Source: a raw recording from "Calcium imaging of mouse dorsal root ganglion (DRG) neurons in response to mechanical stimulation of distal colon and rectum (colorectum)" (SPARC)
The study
The authors harvest mouse colorectum, spinal nerves and attached T12 to S1 DRGs, keep them in warm Krebs solution, stimulate the colorectum mechanically (distension, mucosal shear) and chemically, and image which DRG neurons respond and where they lie.

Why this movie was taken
It is one of many recordings made across ganglia, animals and stimuli; nobody chose it for what it shows, and it may be uneventful. It films the L1 ganglion of a female mouse, 25.1 weeks, saline group. VGLUT2 sensory neurons express GCaMP6f (brighter when calcium rises); widefield. Only a small share of a ganglion's neurons serve the colon. From the file name, the stimulus is probably graded distension (15 to 60 mmHg); onset times are not recorded. Top: fluorescence as deposited, reduced in size. Bottom: same field, aligned, each spot's rise over baseline relative to its surroundings (black none, white 4%), lightly smoothed; it hides field-wide changes, and focus shifts, movement or debris can light it up. Rings or crescents during shifts are probably dust. 175 frames, one in 12 of 2100, so brief events can be missed. No time stamps (complete recordings in this series last about 30 to 35 s); scale unknown.

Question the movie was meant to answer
Do any neurons in this ganglion change their calcium signal during the colorectal stimulus, and if so, which and when?

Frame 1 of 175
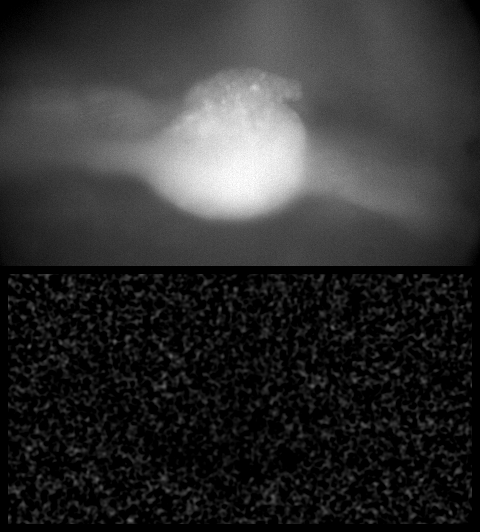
The L1 dorsal root ganglion houses the cell bodies of sensory neurons. Each sends one axon branch to the periphery and another to the spinal cord, and the bundles leaving both sides of the bright swelling are presumably the spinal nerve and dorsal root, though the frame does not show which is which. Individual rounded cell bodies stand out only in the cap along one edge; the rest of the ganglion merges into a glow, because widefield light from many GCaMP6f-filled cells at different depths overlaps.

Colonic afferents reaching thoracolumbar ganglia such as L1 are known to travel mainly in the lumbar splanchnic nerves. Distension stretches their endings, opens mechanically gated channels and triggers action potentials. Spikes that invade the soma open voltage-gated calcium channels, and GCaMP6f brightens within a fraction of a second, then fades more slowly as calcium is cleared. The experiment asks which few somata do this as pressure rises.

For now the neurons show no detectable response. The rise map holds only fine speckle, spread inside and outside the ganglion alike, as expected of camera noise. The few brighter somata in the cap probably hold more indicator or lie in better focus; steady brightness alone does not show that they are firing.

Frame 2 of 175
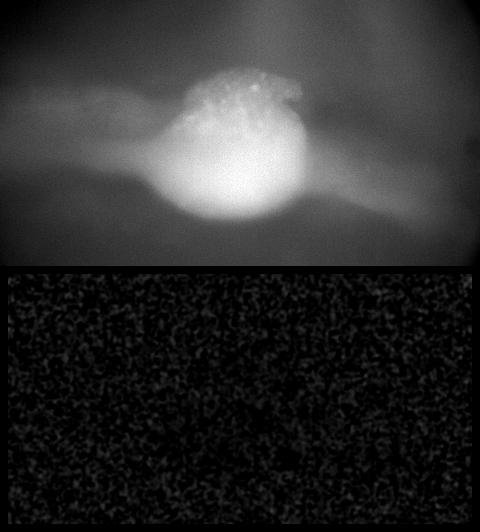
The L1 neurons remain at their resting calcium level, with no soma brightening over its surroundings. The rise map again holds fine speckle, now fainter across the whole field, including the areas outside the ganglion where there are no cell bodies. A drop shared by tissue and empty background is a change in noise or processing, not neurons clearing calcium. One small rounded spot at the ganglion's lower margin is faintly free of speckle. The brighter somata in the cap keep the same positions and look unchanged, which fits the earlier reading that they differ in indicator content or focus rather than in firing.

This silence fits a colon not yet distended, or pressure still below the threshold of any afferent whose soma is visible here; one more sample cannot tell the two apart. In a closely related mouse preparation, single action potentials gave resolvable GCaMP6f transients in sensory somata (PMC6513768), so a well-focused cell here would probably show even sparse firing. Deeper somata, diluted by out-of-focus glow, could still hide it.

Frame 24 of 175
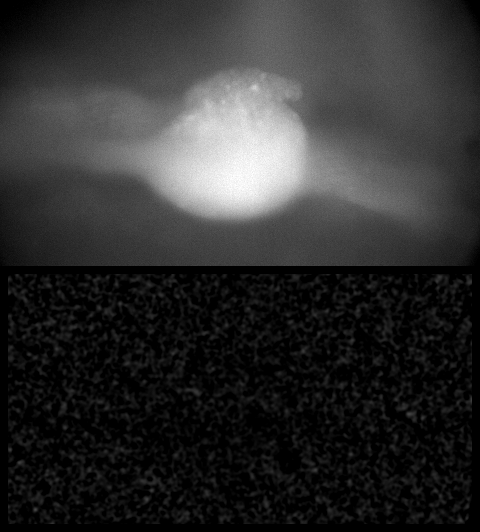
The L1 neurons stay quiet over this stretch, about 4 s if the recording has the usual length: no soma in the cap or the ganglion body rises and holds above the noise. A soma firing a sustained train would probably accumulate calcium and stay bright across several of these samples, so prolonged strong firing is unlikely in any cell clearly visible here. The ganglion also holds its position, with no shift that might betray the colon being pressurised. The faint patch now near the nerve is one frame's flicker and lies away from the cell bodies.

One feature does persist. The rounded spot at the ganglion's lower margin stays free of speckle; it sits just under 1% below its baseline relative to its surroundings. It is not a calcium rise. It could be a soma whose baseline was set partly by brighter moments, or dust or a slight focus difference on this steep brightness edge; its later behaviour may help to separate these.

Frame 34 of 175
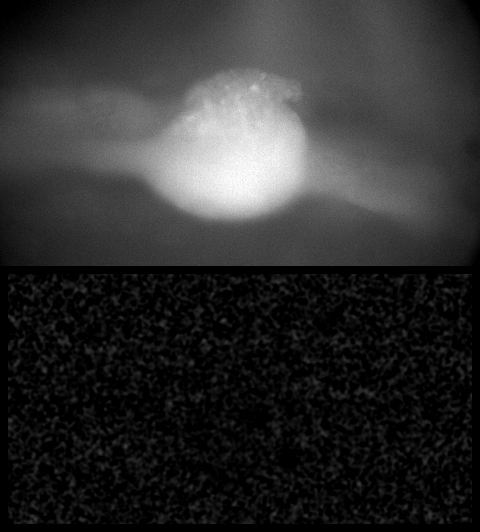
The colon has probably received its first distension step, but no L1 neuron responds yet. Near the end of this stretch of about 2 s, the ganglion shifts sideways by a small fraction of a soma's width and holds there, as ganglia attached to the colorectum do in other distension recordings of this series. The movement is an indirect marker, since no pressure trace exists. No soma in the cap or ganglion body brightens and holds, so if pressure has risen it has not yet driven strong firing in any clearly visible cell. GCaMP6f typically takes several tenths of a second to fade after a burst, so such a burst should have spanned more than one sample.

The speckle-free spot at the lower margin persists, although its signal has begun to creep upward, which looks more like slow drift than a soma relaxing after a burst. A fainter dark patch within the ganglion body lies close to a ring that stays put from one recording of this ganglion to the next, so it is probably dust, not a cell.

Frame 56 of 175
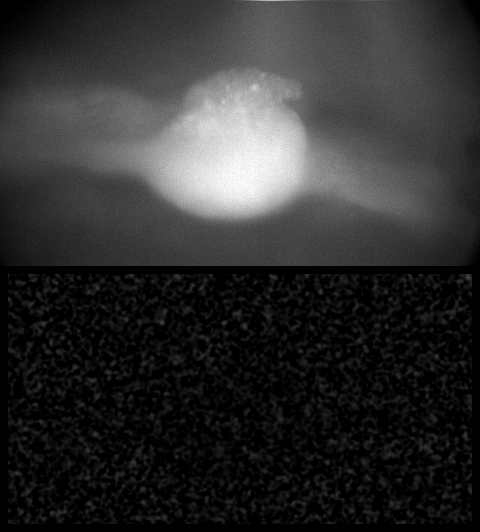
The L1 neurons show no calcium response through what is probably the whole of the first distension step. The ganglion keeps its shifted position for most of this stretch of about 4 s and drifts partly back at the end, as expected if pressure is held and then released; the same laboratory has used 5 s steps starting at 15 mmHg (PMC6513768). No soma in the cap or ganglion body brightens and holds, and the faint patch now present lies outside the ganglion, where there are no cell bodies. If this was the lowest pressure, any afferent in clear view has a higher threshold, or does not serve the colon at all.

The speckle-free spot at the lower margin has filled in gradually, its signal rising by roughly half a percent without a step or a peak. A neuron's resting calcium could drift this way, but slow refocusing or movement seems more likely, since the spot sits on a steep brightness edge with no soma resolved there.

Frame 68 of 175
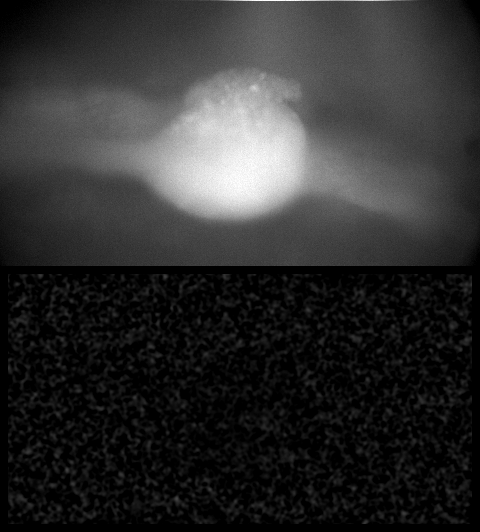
The L1 neurons remain at resting calcium over roughly another 2 s, although a second distension step has probably begun. The ganglion, after settling partly back, shifts again in the same direction and further than before, about halfway through the stretch. No soma in the cap or ganglion body rises clearly above the noise and holds, and the faint patch outside the ganglion in the last frame has gone, so it was flicker. A loose cluster of specks within the ganglion body lies close to a fixed ring that is probably dust; it has no soma-like outline and I would not count it as a response.

Such silence is plausible for L1. In other mouse work most mechanosensitive splanchnic afferents are mesenteric or serosal endings, which respond to stretch only when it is strong, while low-threshold muscular endings make up about 10% there against 21% in the pelvic supply (PMC6288476). L1 may therefore hold few afferents sensitive to low distension, and possibly none in view.

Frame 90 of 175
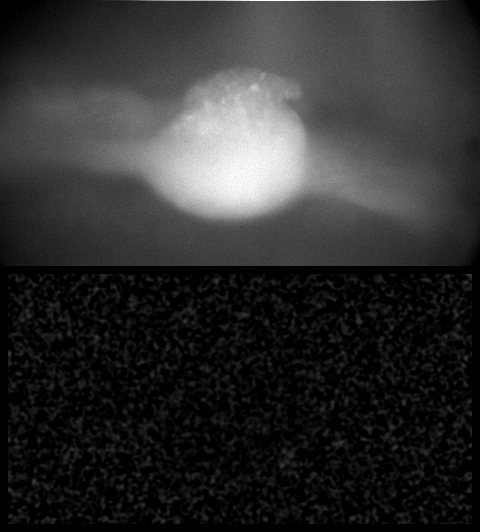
One L1 neuron has fired. A single soma in the cap, at the end nearest one nerve trunk, brightens within about one sample, roughly midway through this stretch of about 4 s, to some 7% over its surroundings. It then fades into the speckle over about four samples. The rise is compact, soma-sized and fixed in place, and neighbours stay level, so spikes opening the soma's calcium channels explain it far better than movement. With so fast a rise and no plateau, one spike or a short group is enough; single spikes can be resolved in such somata (PMC6513768).

The shifted position of the ganglion suggests that the second distension step is still being held, released only near the end. The cell fired about 3 s into that step, so it did not respond to its onset; a late-recruited afferent and spontaneous firing both remain possible.

A broad patch at the lower margin, where the speckle-free spot was, now stands slightly above its surroundings. It has climbed slowly and smoothly with no matching jump, which favours drift or refocusing at the steep edge over firing.

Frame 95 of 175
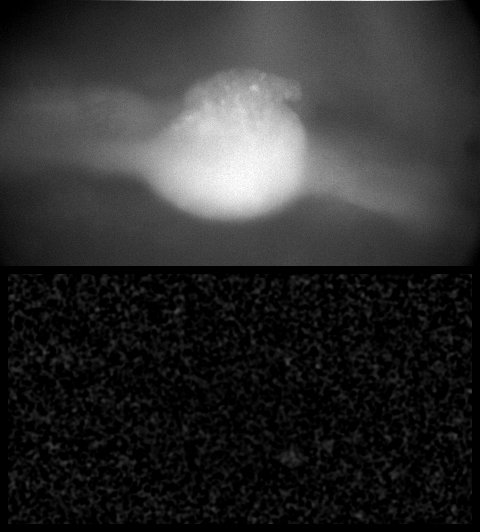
The cap neuron is back at rest over this stretch of about 1 s, with at most a hint of a new rise in the last sample. The ganglion had drifted partly back, as if pressure was released, and shifts again at the very end, so a third distension step is probably just starting.

The patch at the ganglion's lower margin, close to where one nerve trunk leaves, continues the slow climb it has shown since it was the speckle-free spot there, and now clears the surrounding speckle while staying far below the 4% ceiling. A deep neuron firing steadily at a low rate could raise calcium gradually, but it would have to start below baseline and climb smoothly for many seconds. The patch is also about twice as wide as the active cap soma and lies on a steep brightness edge, so tissue drift or refocusing is the better explanation. A second, fainter patch over the nerve just outside the ganglion, where few somata are expected, points the same way.

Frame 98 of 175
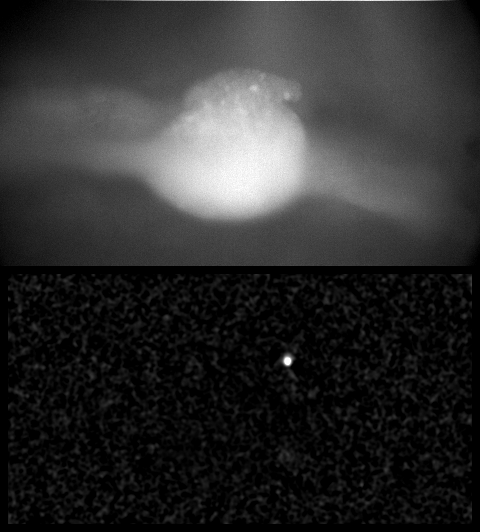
The same cap neuron has fired again, more strongly. Its soma goes from barely above noise to beyond the map's 4% ceiling within about half a second, if the recording has the usual length, reaching some 14% over its surroundings, about twice its first event. It is now plainly visible in the raw fluorescence. The soma brightens in two stages, first to about 7% and then to its peak, which suggests several spikes in a train adding calcium faster than the cell clears it. The rise is compact and fixed in place while neighbouring somata stay level, so movement or refocusing is unlikely.

The rise begins within about a sample of the ganglion's third sideways shift, the probable start of the third distension step. A colonic afferent whose threshold has been crossed would fire then; one coincidence does not prove it, and spontaneous activity remains possible.

The lower-margin patch stays at about the same level, unaffected by this burst. A faint streak beside the active soma could be its axon, but is close to noise.

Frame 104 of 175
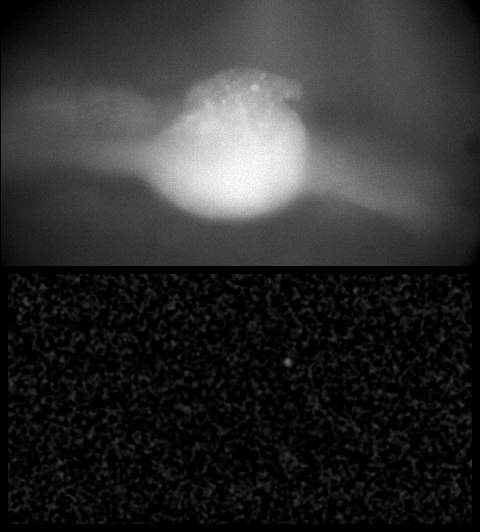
The cap neuron has stopped firing, or nearly so, and is clearing its calcium. Its soma dims over about 1 s, if the recording has the usual length, from above the 4% ceiling to modestly above the noise, and is now faint in the raw fluorescence. The signal halves in about half a second, plausible for GCaMP6f unbinding while pumps and mitochondria remove calcium. The fall hesitates briefly about halfway, which could be a spike or two added to the decay, or just noise, so a brief burst fits better than sustained firing.

The ganglion's shifted position suggests that the third distension step is still held. An afferent that fires at the onset of a pressure step and then adapts would behave this way; mesenteric afferents in the splanchnic supply are often rapidly adapting with noxious-range thresholds (PMC6288476). Spontaneous activity is not excluded. No other soma joins in.

The suspected axon streak vanished almost at once; it was probably noise. The lower-margin patch holds its level while the soma decays, so the two signals do not share a time course.

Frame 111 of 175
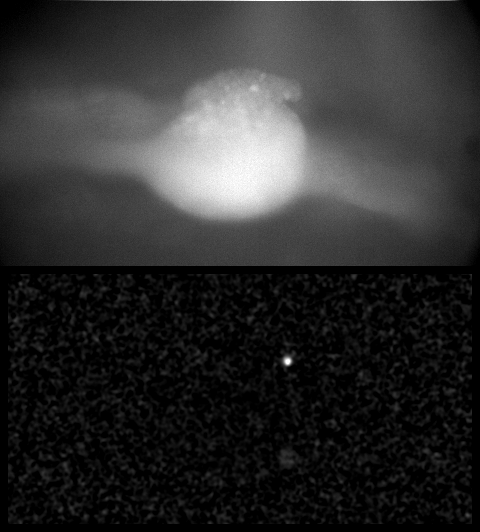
The same cap neuron fires yet again, its third event. Its soma first finished clearing calcium, falling into the speckle, then rose again to the map's 4% ceiling within about half a second and is still there, roughly 2.5 s after its previous burst began if the recording has the usual length. Renewed firing must be reloading the cell faster than it clears calcium; in the raw fluorescence this peak is about 11%, somewhat below the last one.

The full recovery between bursts shows separate spike trains rather than one prolonged discharge. The ganglion still holds its shifted position, so both recent bursts probably fall within one distension step. That rules out one burst per pressure step and makes a purely adapting response a poorer explanation; irregular discharge under held pressure, small colonic contractions or intrinsic bursting could each produce it.

No other resolved soma clearly joins in. The lower-margin patch is only marginally stronger than before, within the slow rise and noise it already showed, so it gives little support for a second neuron sharing the input.

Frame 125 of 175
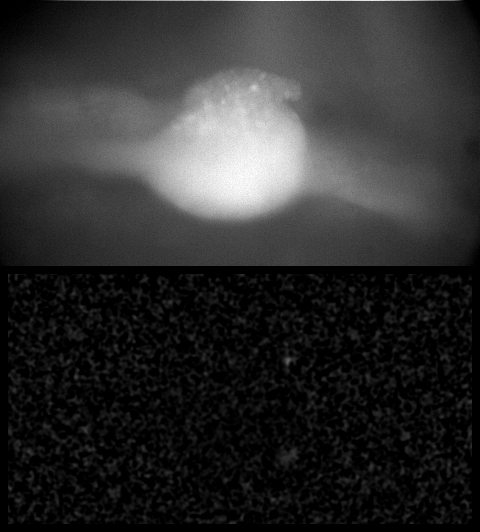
The cap neuron has fired a fourth burst and is again clearing its calcium. After the previous burst its soma fell almost into the speckle, returned to the 4% ceiling within about half a second, stayed there for roughly as long, then faded to the weak remnant seen now. Each steep refill needs new calcium entry, presumably through voltage-gated channels opened by another spike train.

The gaps between burst onsets have shortened, about 3, 2.5 and then 1.5 s if the recording has the usual length. The last three bursts all began while the ganglion held its third shift; soon after the fourth, it moves back, so the pressure step has probably ended and the cell has not refilled since. Irregular discharge during held pressure fits this well. A spontaneous episode could match it by chance.

A much fainter spot at the cap's broad end, near other bright somata, stands slightly above the noise through much of this stretch. It may be another weakly active cell or slight movement. The lower-margin patch stays level through the soma's fall, rise and fall, which again separates the two.

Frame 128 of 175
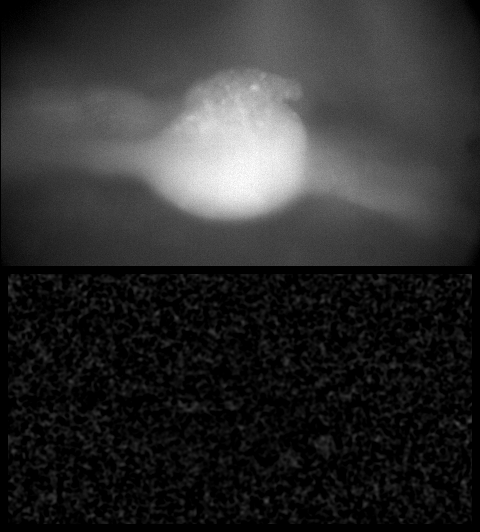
The cap neuron has finished clearing the calcium from its fourth burst. Its soma fades at each sample and now barely rises above the speckle, about half a second later if the recording has the usual length. With no new spike train opening its calcium channels, pumps and mitochondria have probably caught up with the influx, while any lone spike could still be hidden in the noise. So this is another near-complete recovery, which again argues for separate bursts rather than one continuous discharge.

The ganglion shifts sideways once more in the last samples, probably the start of a fourth distension step, and the cap neuron has not yet answered it. A weak horizontal band on the ganglion's shoulder appears with this shift, exactly where a ring stays fixed in both recordings of this ganglion, so it is dust moving relative to the tissue, not neurons. A faint patch also reappears over the nerve just outside the ganglion, where few somata are expected, and is probably movement too. The lower-margin patch is little changed. No other resolved soma responds.

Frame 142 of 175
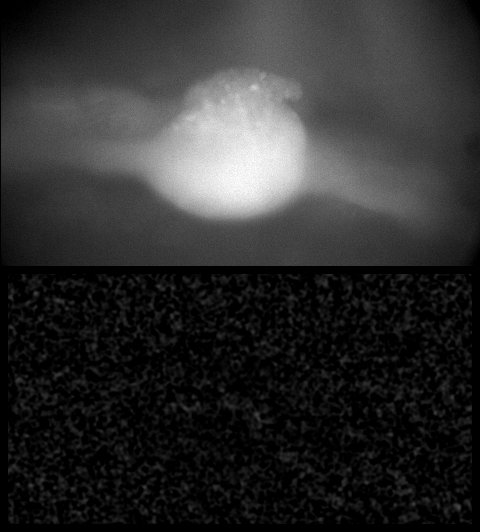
The cap neuron has stayed silent for about 2.5 s more, if the recording has the usual length. Its soma merges into the speckle and never refills, so no new burst has loaded it with calcium, although single weak events could be missed. About 5 s have now passed since the fourth burst began, longer than any earlier gap.

The ganglion meanwhile holds its largest shift so far, so the fourth and probably highest pressure step is under way without a response. Distension afferents in mouse lumbosacral ganglia that respond to 30 or 45 mmHg also respond at 60 mmHg (PMC6513768), so this cell does not follow that pattern. Its ending may have adapted, a slow potassium current built up by earlier firing may restrain it, or the earlier bursts may have been spontaneous or driven by something other than pressure.

No other resolved soma responds. The shoulder band and a faint streak just below the cap follow the rims of fixed dust rings. The lower-margin patch persists weakly, without following the cap neuron's silence.

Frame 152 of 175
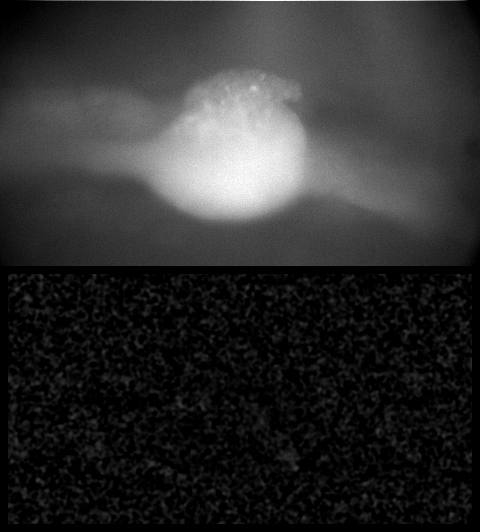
The cap neuron stays silent for roughly another 2 s, if the recording has the usual length, to the end of what is probably the fourth distension step. The ganglion holds its largest shift for most of this stretch and moves back in the last samples. The soma remains lost in the speckle throughout, so no burst has reloaded it with calcium, and about 6 to 7 s have passed since its fourth burst began. A response to pressure that simply grew with each step is therefore ruled out for this cell. A lasting adaptation, a threshold changed by the preceding step, or the end of a spontaneous episode all remain possible.

The lower-margin patch stays near the level it reached earlier, and its small fluctuations are within the noise. It does not depend on the cap neuron's firing and is still better explained by drift or focus at the tissue edge than by a deep soma. The thin streaks on the shoulder and below the cap lie on fixed dust rings and fade as the ganglion moves back. No other resolved soma responds.

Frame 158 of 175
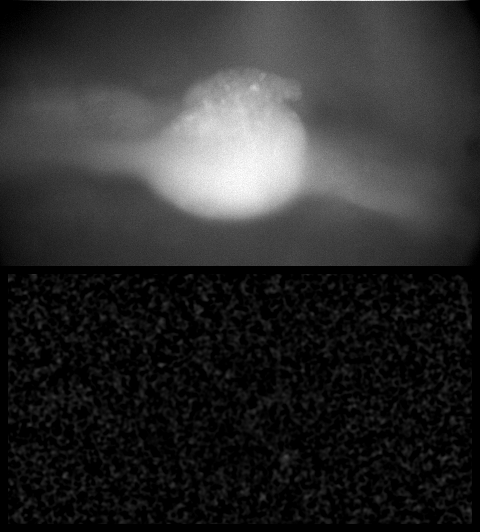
The cap neuron is still silent after roughly another second, if the recording has the usual length. Its soma stays within the speckle, so no burst has reloaded it with calcium. The ganglion stays where it settled after its last shift, so the colon has probably been relieved of pressure; silence now says little about whether the ending can still respond.

The lower-margin patch never quite disappears. In the last two samples it draws into a smaller, brighter core, still far below the map's 4% ceiling. A deep neuron firing a few spikes could do this, but two samples of a near-noise signal, on a steep edge with no soma resolved beneath, are within reach of noise. Because the patch as a whole rose slowly from below its baseline and then levelled off, with no burst-like jump, drift or refocusing remains the likelier source. No other soma responds.

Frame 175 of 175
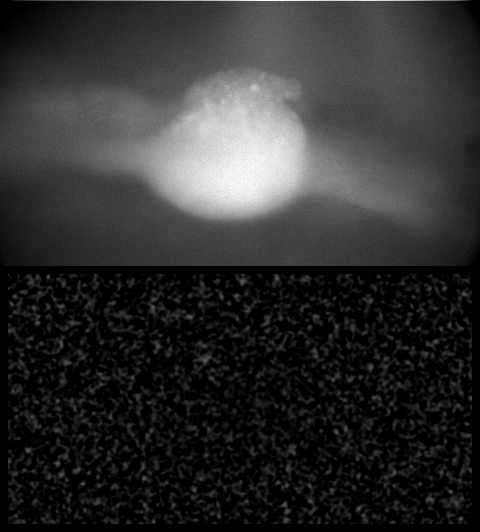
The neuron that fired four times shows no further burst before the recording ends, about 3 s later if it has the usual length, so its last refill lies some 10 to 11 s back.

A weak candidate is visible at the cap's broad end, in a different cell or group of cells, where a similarly faint rise accompanied the last bursts. It gathers into a small spot at about 0.5%, weakens, almost vanishes, then returns in the final frame. A few spikes at a time could do this, but slight movement of neighbouring bright somata could too, and speckle strengthens across the whole field in that frame, so its return is weak evidence. The lower-margin patch persists until then, when stronger noise hides it; slow drift explains it best.

Overall, one L1 neuron clearly changed its calcium, in four events beginning just before halfway. Small stepwise shifts of the ganglion place the first late in a probable second distension step and the other three in the third, with none in the fourth. Distension may have driven them, but movement is only a proxy for pressure, and the silence at the last step argues against simple pressure coding.

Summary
The L1 ganglion holds sensory neuron somata that take up calcium through voltage-gated channels when spikes invade them. GCaMP6f reports that load until pumps and mitochondria clear it. No times are stamped; those below assume a 30 to 35 s recording.

One cap neuron fired four times. A small first event rose at frames 79 to 80 (about 14 to 16 s), reached about 7% over its surroundings and faded by frame 84. Larger bursts of about 11 to 14% began near frames 96, 109 and 117, so the gaps shortened from roughly 3 to 2.5 to 1.5 s. After each its calcium fell nearly to the noise, so these were probably separate spike trains. It then stayed silent to frame 175.

The ganglion also shifted by a fraction of a soma's width in four steps, near frames 31 to 56, 63 to 88, 95 to 119 and 128 to 151. Other distension recordings of this series show steps of the same length and spacing; a shear recording does not. They probably mark the pressure steps.

A lower-margin patch climbed slowly from below baseline to a plateau, most likely drift or focus. A faint spot at the cap's broad end rose twice and remains uncertain.

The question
Yes, one neuron clearly changed its calcium: the cap soma near one nerve trunk, at frames 79 to 83, 96 to 106, 109 to 116 and 117 to 127. Its compact, fixed outline, with level neighbours, makes movement an unlikely cause.

Its first event came late in the probable second step, its strongest within about one sample of the third step's onset, and two more later in the third. It was silent in the first and the fourth, probably highest, step. Distension may have driven it, but the movie does not prove this: tissue movement is only a proxy for pressure, and spontaneous firing looks the same. The spot at the cap's broad end (about frames 106 to 130 and 159 to 175) is only a possible response. Brief events between sampled frames and deep, blurred neurons could have been missed.

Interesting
1. The neuron fired in the probable second and third steps but not the fourth. In mouse lumbosacral ganglia, afferents answering 30 or 45 mmHg also answer 60 mmHg (PMC6513768), so adaptation, a restraining potassium current or a spontaneous episode must be considered. The events are nearly certain; their cause is unknown. Pressure records, repeated distensions and unstimulated controls would separate these.

2. The neuron responded alone among clearly resolved somata. A second recording of this ganglion, apparently at another focal plane, shows three other somata brightening, so this view samples only some of the active cells. Confidence is moderate that no resolved neighbour fired strongly here, but low for deeper cells. Retrograde tracing from the colon, and optical sectioning, would test how many serve the colon.

3. The lower-margin patch rose over many seconds without following the cap neuron. A deep soma firing slowly is not excluded, but the smooth rise, breadth and edge position favour drift; a similar slow edge signal appears in the second recording. A calcium-insensitive reference fluorophore would settle it.

